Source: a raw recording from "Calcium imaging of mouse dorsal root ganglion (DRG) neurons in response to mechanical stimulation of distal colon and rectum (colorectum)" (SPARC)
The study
The authors record from DRGs still connected to the colorectum ex vivo, apply mechanical stimuli (distension, mucosal shear) and then chemicals, and ask which sensory neurons respond and where they lie in thoracolumbar and lumbosacral ganglia.

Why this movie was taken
It is one of many recordings made to survey ganglia, stimuli and animals; it was not chosen for its content. It shows the L6 DRG of a female mouse (16.7 weeks, saline group). VGLUT2 sensory neurons express GCaMP6f (brighter when calcium rises); widefield. The stimulus, read from the file name, is fluid flow along the colorectal lining (the record gives 20-30 ml/min); its onset is not recorded. "lyr3" probably means a focal layer. Only a small share of a ganglion's neurons serve the colon. Top: fluorescence as deposited, reduced in size. Bottom: the same field aligned, showing each spot's rise over baseline relative to its surroundings (black none, white 4%), lightly smoothed; it hides field-wide changes, and movement, focus shifts or debris can light it up. 175 frames, listed as 0-34.8 s, one kept in 12, so brief events may be missed. Scale unknown; the record's pixel size and frame rate do not fit this file.

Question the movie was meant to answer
Do any neurons in this ganglion change their calcium signal during mucosal shear, and if so which, where and when?

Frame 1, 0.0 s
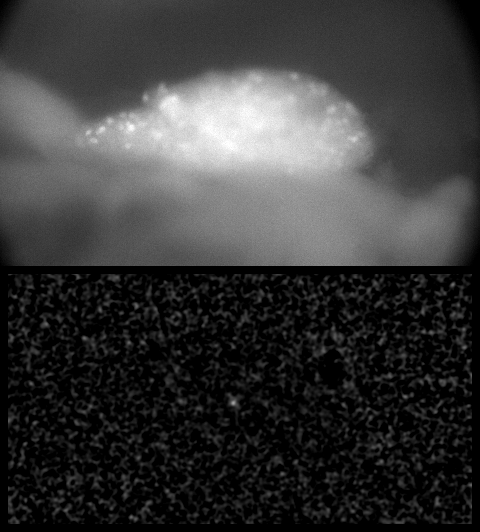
This L6 dorsal root ganglion holds the cell bodies of sensory neurons, each with one axon branch running out to a target and another into the spinal cord. The ganglion is the bright dome; the dimmer tissue around it is probably attached root, nerve or supporting tissue. Only some of its cells serve the colorectum, through pelvic afferents. In work elsewhere, fluid flow along the lining excites mucosal endings, probably by opening mechanically gated channels directly or through signals from the epithelium. Spikes reaching the soma open voltage-gated calcium channels, and GCaMP6f reports the calcium entry. The experiment asks which somata do this during shear.

At the start, most neurons show no distinct calcium rise. Many somata along the dome's edge and at its tapered end are bright in the raw image, but that reflects reporter level, resting calcium and focus as much as activity; deeper cells blur into a haze. One small spot in the central ganglion is already slightly above baseline, perhaps a spontaneously active neuron or one decaying from earlier firing. A patch near the opposite shoulder sits below its baseline, which could be lower calcium or a shift in tissue or focus. With flow onset unknown, neither can yet be tied to shear.

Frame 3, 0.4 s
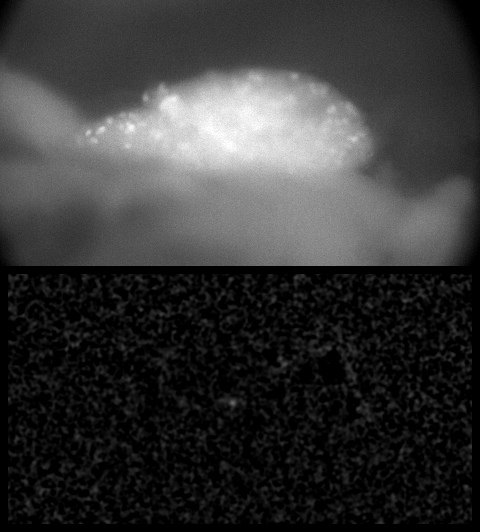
No neuron has begun a clear new calcium rise. The small spot in the central ganglion stays in place and dims slightly over the interval. If it is a soma, this fits a neuron clearing calcium after earlier firing, with pumps and exchangers removing it while GCaMP6f unbinds. However, the background grain also weakens, probably because smoothing has less to average at the start of the recording, so part of the decline may not be biological.

The below-baseline patch near the opposite shoulder persists and now has a fainter dark extension toward the centre, with a weak rim around it. Because it spans an area rather than one compact soma, a small tissue or focus shift remains plausible. Another possibility is that cells there are brighter later, which would raise the baseline they are measured against. Inhibition cannot be inferred from it. Nothing here yet indicates a response to shear.

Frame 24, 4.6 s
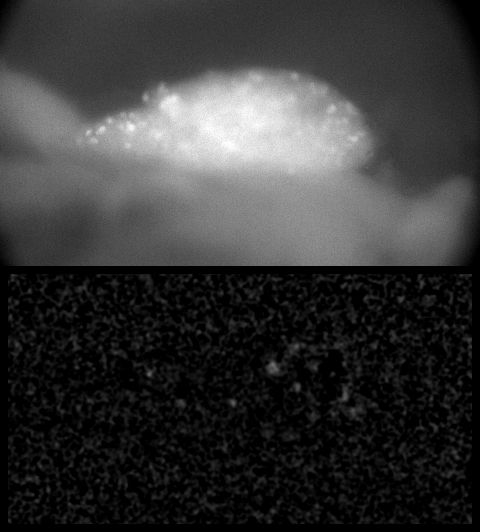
Several neurons begin to raise calcium as the whole ganglion is jolted, so flow has probably just started. From about 4.2 s the tissue shifts by a small fraction of a soma. Other shear recordings of this ganglion show a similar jolt near this time, and a distension recording jolts at each pressure step, so the shift probably reports fluid entering the colorectum. The bright streak beside the dark patch is the start of rises in two adjoining small somata, lit at 4.4-4.6 s. The displacement itself is too small to make rises of this kind.

One neuron between the centre and the opposite shoulder starts slightly earlier, at about 3.7 s, and reaches roughly 1.5% by 4.6 s, so its link to flow is less secure. A different spot nearer the centre was up from about 1.2 to 3.4 s and has faded.

Other activity precedes the jolt. The central spot, down by 1.2 s, returns to about 1.5% near 4.2 s, and a spot in the tapered half pulses near 0.8 and 2.0 s. Such scattered small rises fit short spike bursts in neurons active without flow, although at this size some could be flicker.

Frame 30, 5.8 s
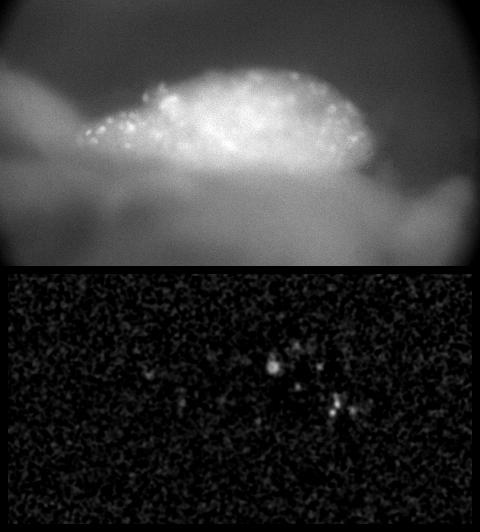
Neurons across the opposite half of the ganglion are now raising calcium together, as expected if flow began at the jolt. The neuron between the centre and the opposite shoulder climbs to about 2.5% by 5.6 s as a compact, round signal. Near the opposite end, one small soma peaks at about 1.5% near 5.0 s and dips, while two beside it rise over about a second to above 2%. A neuron nearer that end, one on the shoulder and one far toward the tapered end also rise by 4.8-5.4 s.

Firing explains this better than movement. The tissue settles by about 4.8 s, yet the signals keep climbing, each compact and fixed in place. Climbs lasting a second or more suggest repeated spikes adding calcium faster than it is cleared. In published recordings from this type of preparation, L6 holds mucosal and muscular-mucosal afferents that answer luminal flow (PMC6513768); these cells could be such afferents, but their targets are not labelled here.

The central spot is indistinct again, and most of the ganglion stays quiet.

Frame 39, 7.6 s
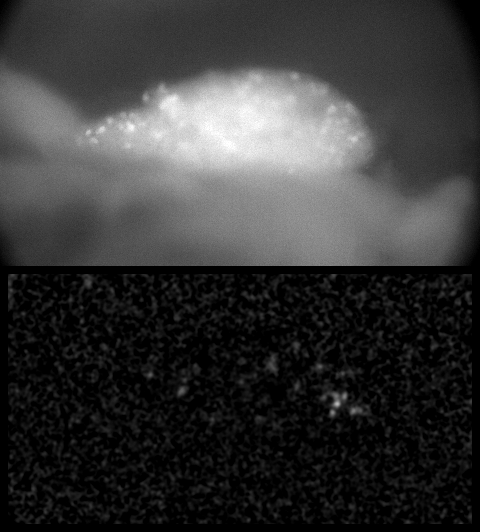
Some neurons that rose after the jolt are already clearing calcium while their neighbours keep firing. The neuron between the centre and the opposite shoulder falls from about 2.5% to 1% by 7.6 s. GCaMP6f fading over a second or two fits a spike train that slows soon after flow begins. Its taller late outline is probably a second, weaker soma beside it toward the dome's edge.

Near the opposite end, one soma in the cluster fires again, climbing from under 1% to just over 3% at 6.8 s and halving by 7.6 s. Two neighbours hold near 2%, and the soma beyond them toward the end stays near 1.5%. These spots keep their positions and peak at different times, so they are separate somata. The tissue is nearly still throughout, so displacement cannot account for the sequence.

Staggered peaks after a shared start suggest that afferents differ in how quickly they adapt to flow. Most of the ganglion remains quiet.

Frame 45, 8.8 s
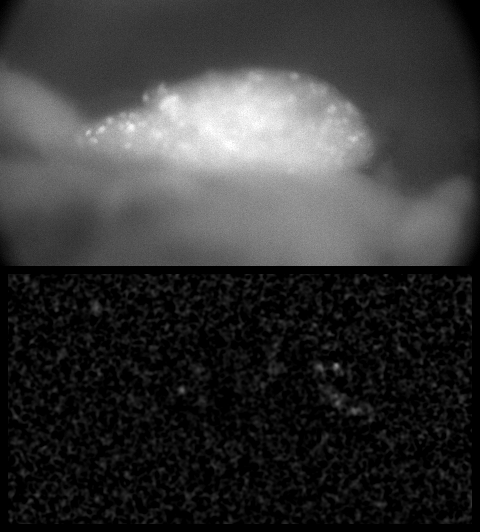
The early responders are clearing calcium while other neurons join in. Near the opposite end, the soma that peaked at 6.8 s and the lowest of the cluster fade to under 1% by 8.8 s, while a third falls from about 2% to 1% and the one beyond stays above 1%. The weakened spots overlap into a slanting band, but each dims in place.

Nearer the dome's edge, two compact somata start to fire. One appears by 7.6 s, reaches about 1.5% at 8.4 s and is falling by 8.8 s; the other rises from about 8 s to 1.5% by 8.8 s. The tissue holds still as cluster and edge change over, so later recruitment during continuing flow fits better than movement. Whether flow itself recruits these late cells remains a guess.

The neuron between the centre and the shoulder fades to a thin trace as its calcium clears. A small spot toward the tapered end holds near 1%. Outside the ganglion, another spot drifts steadily, probably debris in the bath.

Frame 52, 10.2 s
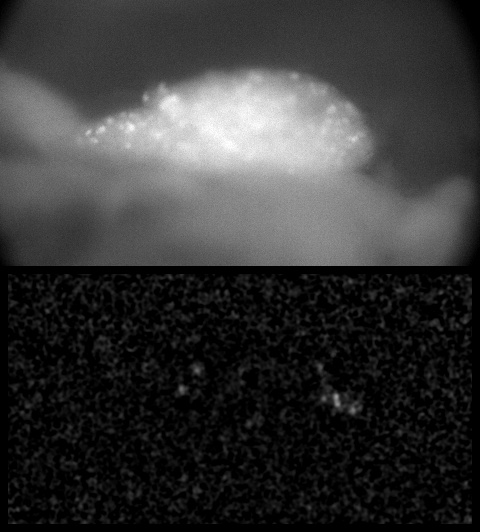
Neighbouring neurons are changing their firing independently. Nearer the dome's edge, the brighter soma peaks at about 1.8% near 9.0-9.2 s and fades to almost nothing by 10.0 s, while its partner is already weak. Near the opposite end, by contrast, one soma climbs from about 1% to 1.9% by 10.0 s and another to 1.8% by 9.6 s. The tissue barely moves over these changes, so opposite changes in fixed neighbours argue for separate spike trains.

A fall of about a second in a small rise is compatible with GCaMP6f after a short burst; this indicator is fast enough for single spikes to be followed in DRG somata of this kind of preparation (PMC6513768).

Toward the tapered end, the persistent small spot strengthens to about 1.5% by 10.0 s, and a second one beside it, fainter at 9.0 s, is clear by 9.6 s. Their steady positions fit sustained low-rate firing. Most neurons remain quiet.

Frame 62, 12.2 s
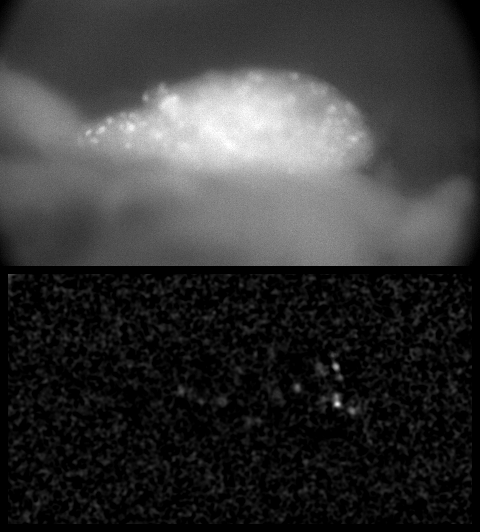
Near the opposite end, two adjoining neurons are holding calcium up through continued spiking. The lower one climbs to about 2.8% by 11.2 s and stays there to 12.0 s, while its partner holds near 2%. Both keep their places on still tissue. If flow began near 4.3 s, these are slowly adapting cells, unlike the neighbour that fired briefly at 6.8 s.

Nearer the dome's edge, the soma that faded by 10.0 s fires again, from nothing at 11.2 s to about 2% by 12.2 s. The dark patch beside it is filling in because cells there are becoming brighter, including one right at the edge that reaches about 1%.

Toward the shoulder, another spot is up at 11.2 s, dips at 11.6 s and returns in the same place. It has pulsed repeatedly since about 3 s, starting before the jolt, so this may be recurrent bursting independent of flow. Toward the tapered end, one of the paired spots is gone by 11.6 s and the other weakens. Activity stays local, and most of the ganglion is quiet.

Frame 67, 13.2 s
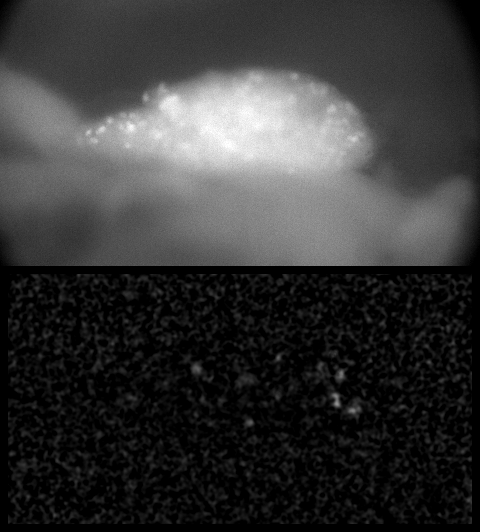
Firing shifts among fixed neighbours near the dome's edge. One soma clears calcium, falling from about 2% at 12.4 s to 0.4% by 13.2 s, as a second, clearly separate soma rises to about 1.4%. The tissue stays still, so this handover is better read as one neuron pausing and another starting.

Near the opposite end, the pair that had held calcium up is slowing. The lower soma drops from about 2.5% to 1.6% by 12.8 s, matching its partner at about 1.5%; at equal brightness the two merge visually but neither moves. The pulsing spot toward the shoulder fades again by 12.6 s.

Two weaker candidates appear deeper in the ganglion. One near its base strengthens to about 1% and is compact by 12.8 s; another toward the tapered side emerges from 12.8 s. Low-rate firing is possible for both, though deep cells are blurred and refocusing cannot be ruled out.

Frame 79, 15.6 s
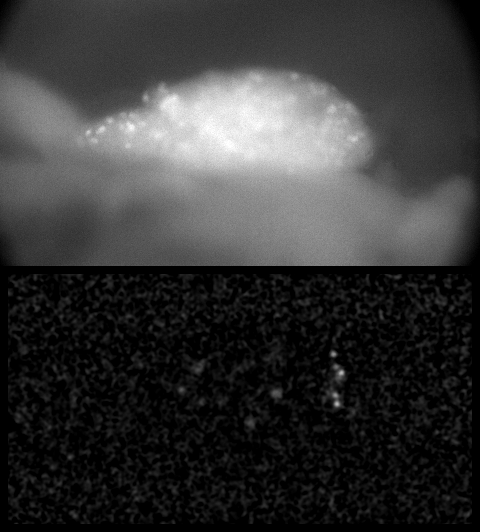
Neurons near the opposite end and edge keep changing their firing separately. The edge neuron that took over at 13.2 s holds its position and climbs to about 2% by 15.6 s. A second, right at the dome's edge, strengthens by 14.4 s and reaches about 1.6% by 15.6 s.

In the cluster, the lower of the adjoining pair falls to about 0.7% near 14.4 s and recovers to 2% by 15.4 s while its partner stays near 1.6%. The soma closer to the end clears from about 2% at 14.0 s to 0.6% by 15.6 s. Gains and losses in adjoining cells with no matching tissue movement fit independent spike trains, with calcium accumulating in some as it is cleared in others.

Deeper, the spot near the base persists at about 1%; the one toward the tapered side fades after 14.0 s. A neuron between the centre and the shoulder, deeper than and separate from the one that peaked at 5.6 s, becomes clear at 15.2-15.6 s, just over 1%.

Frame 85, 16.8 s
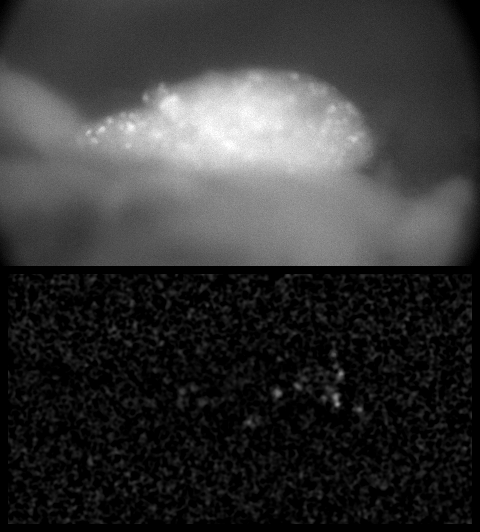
Several neurons weaken briefly near 16.2 s and some then recover, but they are probably not all responding to one event. The cell right at the dome's edge drops from about 1.6% to 0.6%, the lower cluster soma from 2% to about 1.2%, and the deeper neuron between the centre and the shoulder from just over 1% to near nothing. Over the same interval another edge soma rises to about 1.5% at 16.4 s. The tissue barely moves, so brief pauses in separate spike trains fit better than displacement; a small focus change is harder to exclude for these weak signals.

The deeper neuron between the centre and the shoulder returns in the same place to about 1.4% by 16.8 s. It has now risen and fallen more than once since 13.4 s, so recurrent short bursts are likely. The pulsing spot beside it, toward the shoulder, also appears again by 16.6 s, and one farther toward the end shows faintly from 16.4 s. No wider recruitment follows.

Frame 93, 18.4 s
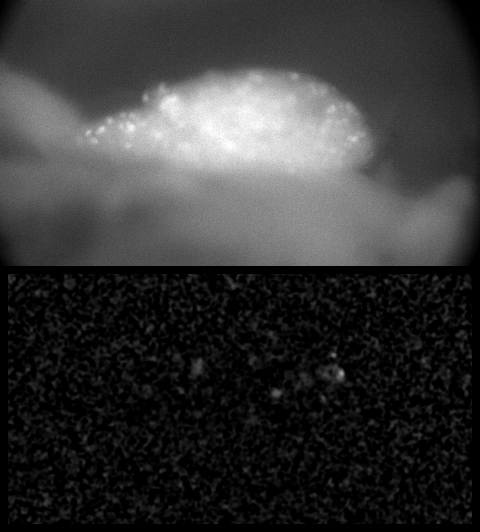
One neuron near the dome's edge is sustaining its firing as the cluster beside it falls quiet. It climbs from about 1.5% to above 2% by 17.6-18.0 s and holds its place. The cell right at the edge also strengthens, to about 1.8% near 18.0 s, before weakening.

The adjoining pair in the cluster is clearing calcium. Both dim in place, from about 1.6% at 16.8-17.2 s to under 0.5% by 18.4 s; the streaks seen at 17.6 s are weak signal crossing background, since neither soma moves. Their decline after some twelve seconds of raised signal would suit adaptation to continuing flow, though nothing here shows the flow rate.

The deeper neuron between the centre and the shoulder falls by 17.2 s, just as the pulsing spot beside it peaks near 1.8%, then returns from 17.8 s. These are two fixed somata with different pulse timing, so the alternation need not mean tissue moving back and forth. A faint broad patch appears toward the tapered side by 18.2 s, too diffuse to call a soma.

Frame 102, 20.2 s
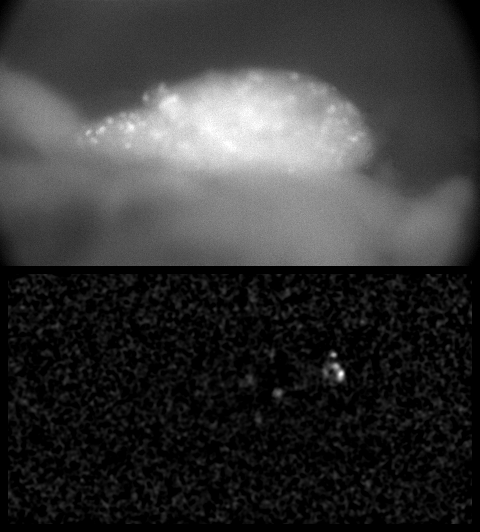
Several neurons near the dome's edge are firing again, strongly enough for calcium entry to outpace clearance. One dips to about 1.4% at 18.8 s, then climbs in place to about 3.3% by 20.0 s. The adjoining soma rises over the same time from under 1% to 2%, the cell right at the edge from 1.2% to 1.8%, and a weaker one completes an arc around a dark gap. They are fixed, separate sources, so the arc is best read as several small somata around a quiet one rather than one large cell. The tissue shifts negligibly during the climb, which argues against the displaced rim of a bright cell.

Neighbours rising together could share an input from the same stretch of gut or some local coupling, but nothing here separates these. Contractions of the colon during flow are another possible drive and are not visible.

The deeper neuron between the centre and the shoulder stays near 1-1.5% in place without joining that climb. The broad patch toward the tapered side fades by 19.0 s, and most of the ganglion stays quiet.

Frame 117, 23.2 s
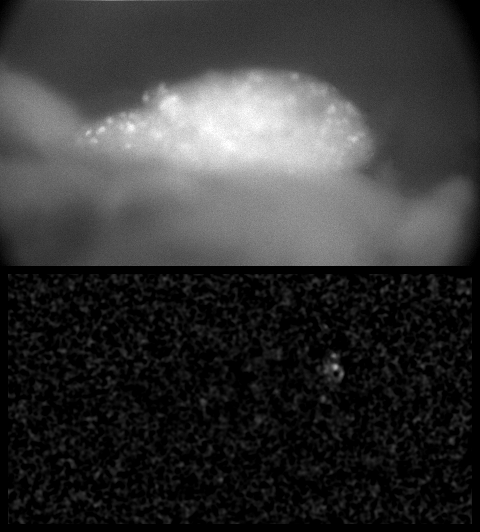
The neurons near the dome's edge are changing over rather than easing off together. The one that led at 20.0 s clears calcium, falling from about 3.2% to under 1% by 22.4 s, as GCaMP6f would after a spike train. Its adjoining neighbour peaks at about 2.8% near 21 s and stays above 2% to 23.2 s. A third, on the inner side, climbs to about 2% by 21.2 s and then halves. At 20.8 s all three are similar in strength around a dark gap. The cell right at the edge dips at 21.6 s and partly recovers by 22.4 s.

The small ring at 23.2 s is what remains as these rises overlap and fade; because its parts rise and fall separately, it is unlikely to be one soma with GCaMP6f excluded from its nucleus. Deeper cells could still blur into it.

The deeper neuron between the centre and the shoulder stays near 1% until 22.8 s, then is nearly lost. A faint spot below the edge group persists from 22.2 s, while another in the tapered half peaks near 22.2 s. There is no wider recruitment.

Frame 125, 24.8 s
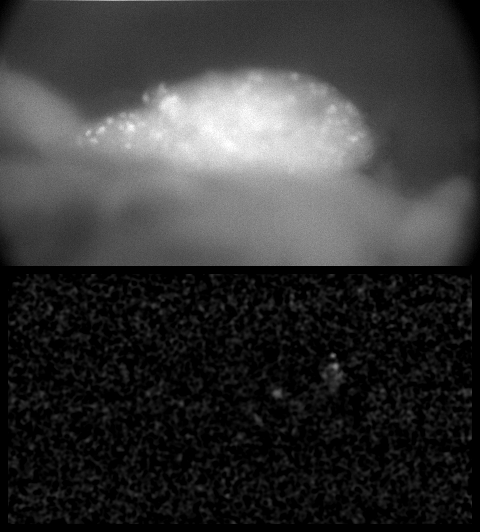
The deeper neuron between the centre and the shoulder is probably firing again. Its signal is nearly absent at 23.6-23.8 s, then reappears in its former place by 24.0 s at about 1.2% and stays modestly raised to 24.8 s. That quick onset fits another short spike burst, like its earlier pulses. The cell right at the dome's edge also dips near 23.6 s and peaks at 24.4 s. The two coincide, but the neuron just inside the edge stays near 2% throughout and the tissue barely moves, so a field-wide disturbance is unlikely.

Near the edge, the inner soma of the former arc continues to clear calcium, the outer one fires weakly again at about 24.4 s, and what is left is one bright point over a diffuse patch. The point keeps its position and dims slightly by 24.8 s. Uneven firing among overlapping cells explains how the ring disappeared.

Most neurons stay quiet, with no wider recruitment.

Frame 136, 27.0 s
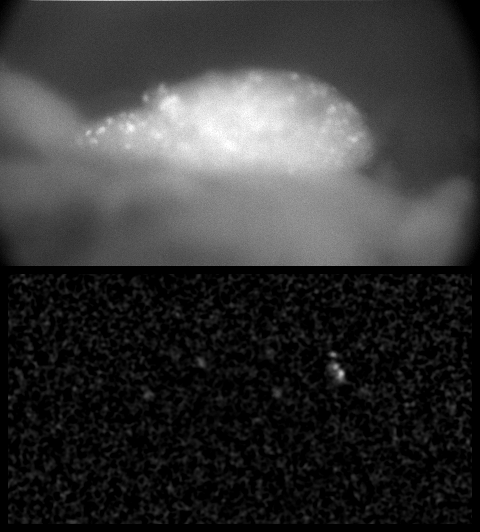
Flow has probably just stopped. Between about 25.8 and 26.4 s the whole ganglion shifts back, opposite in direction to the jolt near 4.3 s; other shear recordings of this ganglion shift at about the same time. If so, flow lasted roughly 22 s of the listed time.

Neurons do not fall silent together at this moment. Near the dome's edge, one soma drops to about 0.2% at 26.0 s, then climbs to about 2.5% by 27.0 s, and the neuron beside it recovers from about 1% to nearly 2%. A climb of this speed fits a spike burst. The shift could add a little to signals beside so sharp an edge, but it is smaller than this rise would need and is over by 26.4 s.

The deeper neuron between the centre and the shoulder keeps its low signal across the shift, so its firing does not follow the flow. Toward the tapered end, one faint spot recurs in place at about 1%. A spot in the tapered half starts to rise by 27.0 s.

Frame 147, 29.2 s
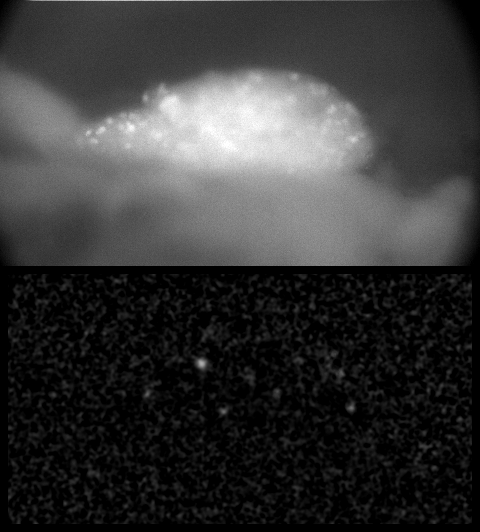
A neuron in the tapered half is probably firing repeatedly, adding calcium faster than it is cleared. Its faint signal at 26.8 s jumps to about 1.5% by 27.2 s, then builds into a compact, round spot of about 2.3% by 29.2 s without moving. The rise starts about a second after the ganglion shifted back and continues on still tissue, so displacement does not explain it. A response to flow ending is possible, but one cell rising once could equally be coincidence; slow focusing is a weaker alternative.

The edge neurons are losing signal. The one that led at 27.0 s falls below 0.5% by 28.0 s, fires briefly to about 1.8% at 28.8 s, and weakens again; its neighbour is almost gone by 29.2 s. Calcium clearance fits, and the timing, within about three seconds of the probable end of flow, would suit afferents losing their drive.

The deeper neuron between the centre and the shoulder peaks modestly at 27.6-28.0 s, then eases. Deeper toward the opposite end, a spot appears at 28.8 s, and another near the base of the tapered half begins to rise.

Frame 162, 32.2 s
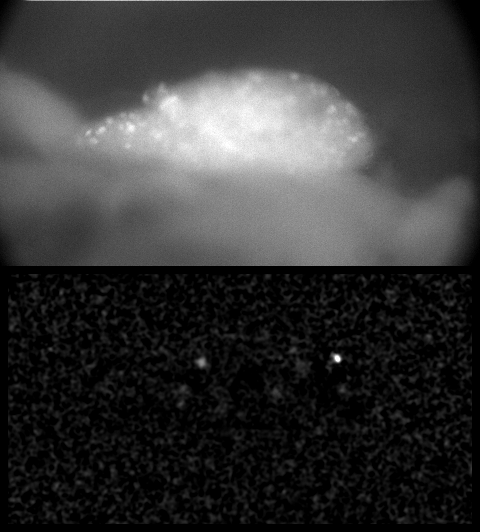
A cell close to the dome's edge probably fired a strong spike burst, giving the largest local rise so far. Its signal is near baseline at 31.0 s, climbs over about 0.6 s and peaks at 31.8 s, several times larger than any earlier rise and beyond the display limit; it is already declining at 32.2 s. That speed suits rapid calcium entry through voltage-gated channels, and the tissue is still. A strong, longer signal occupies the same place in another shear recording of this ganglion, which favours a cell over passing debris. However, it is a thin sliver on the rim rather than a full soma, so debris is not excluded. The weaker edge signals at 30.8-31.2 s are its neighbours. If flow ended near 26 s, this burst came about five seconds later, so flow did not drive it directly.

A neuron near the base of the tapered half has a brief rise of its own, reaching about 1.8% at 30.0 s and clearing by 31.2 s. The neuron above it eases from about 2.4% to 2%, fitting slower firing. The deeper neuron between the centre and the shoulder remains weakly raised, and the spot deeper toward the opposite end is lost by 30.2 s.

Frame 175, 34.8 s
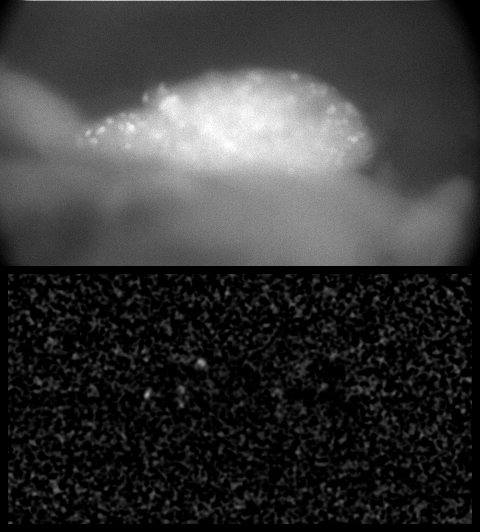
The cell near the dome's edge is probably clearing calcium after its burst. Its signal falls in place from beyond the display limit, roughly halving in 0.7 s, to a faint trace by 33.2 s and is gone by 33.6 s. A rapid rise followed by a graded fall suits a short spike train. The below-baseline area that spreads beside it lies where the edge neurons had been active; with the tissue still, it is best read as those somata returning to a lower resting signal than their average over the recording. They had stopped by about 32-33 s, some six seconds after flow probably ended.

In the tapered half, the compact neuron stays near 2% to the end without moving, fitting continued repeated firing. Two faint spots deeper beside it strengthen by 33.6-34.4 s, and another toward the tapered end rises from 33.6 s and is brightest at 34.8 s, though grain also increases in that last frame. The deeper neuron between the centre and the shoulder continues near 1%. These late signals come without flow if the jolts mark its start and end, so they are better called ongoing activity than a shear response.

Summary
Sensory neurons in this L6 ganglion carry signals from the periphery, some from the colorectum, to the spinal cord. When spikes reach a soma, calcium enters through voltage-gated channels and GCaMP6f brightens; pumps and exchangers then clear it. Most neurons here showed no distinct rise. Most rises seen were about 1-3%.

The ganglion was jolted slightly at 4.2-4.8 s and shifted back at 25.8-26.4 s, probably as flow started and stopped. After the first jolt, a neuron between the centre and the opposite shoulder peaked at 5.6 s, and several small somata near the opposite end rose from 4.4 s. Some cleared within three seconds; others stayed raised until about 18 s. Neurons by the dome's edge joined from about 8 s, peaked near 20-21 s and were quiet by about 32-33 s. A second, deeper neuron between the centre and the shoulder pulsed from about 13 s to the end. A neuron in the tapered half rose after 26.8 s and stayed up. An edge cell gave one large burst at 31.2-33.4 s.

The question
Yes, probably. Several neurons changed calcium during the likely flow period, mainly near the opposite end, edge and shoulder. Rises concentrate just after the first jolt more than time-shuffled traces would, and two of three other shear recordings of this ganglion show the same. The lit sites are compact and fixed, and the tissue is nearly still between jolts, so movement explains little. Limits remain: flow timing is inferred from tissue shifts, the neuron that peaked at 5.6 s began rising just before the jolt, focus changes cannot be wholly excluded, and nothing labels colonic neurons. The late edge burst and the tapered-half rise came after flow probably ended. The quiet majority is not shown to be insensitive, since brief events may be missed and deeper cells blur.

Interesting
1. Some responding sites near the opposite end and edge also rise with pressure steps in a distension recording of this layer. They could be muscular-mucosal afferents, a class making up 18.4% of L6 colorectal afferents in published work (PMC6513768). Moderate confidence that the sites match, low for class. Repeat timed flow and distension with colonic neurons retrogradely labelled.

2. Edge neurons rose seconds after the cluster and outlasted the second jolt. Slow drive, perhaps through epithelial serotonin, is a guess: in isolated enteroendocrine cells, calcium raised by shear takes tens of seconds to recover (PMC6340920). Spread of flow or colonic contraction is an alternative. Low confidence. Repeat timed flow with and without a 5-HT3 antagonist, recording colonic movement.

3. The deeper neuron between the centre and the shoulder pulsed roughly every 1.5 s and ignored the second jolt. Its site begins pulsing after the first jolt in two other shear recordings too. Flow may start a firing mode that then sustains itself, or the cell may simply be spontaneously active. Low confidence. Record longer before and after flow, then block conduction between gut and ganglion.

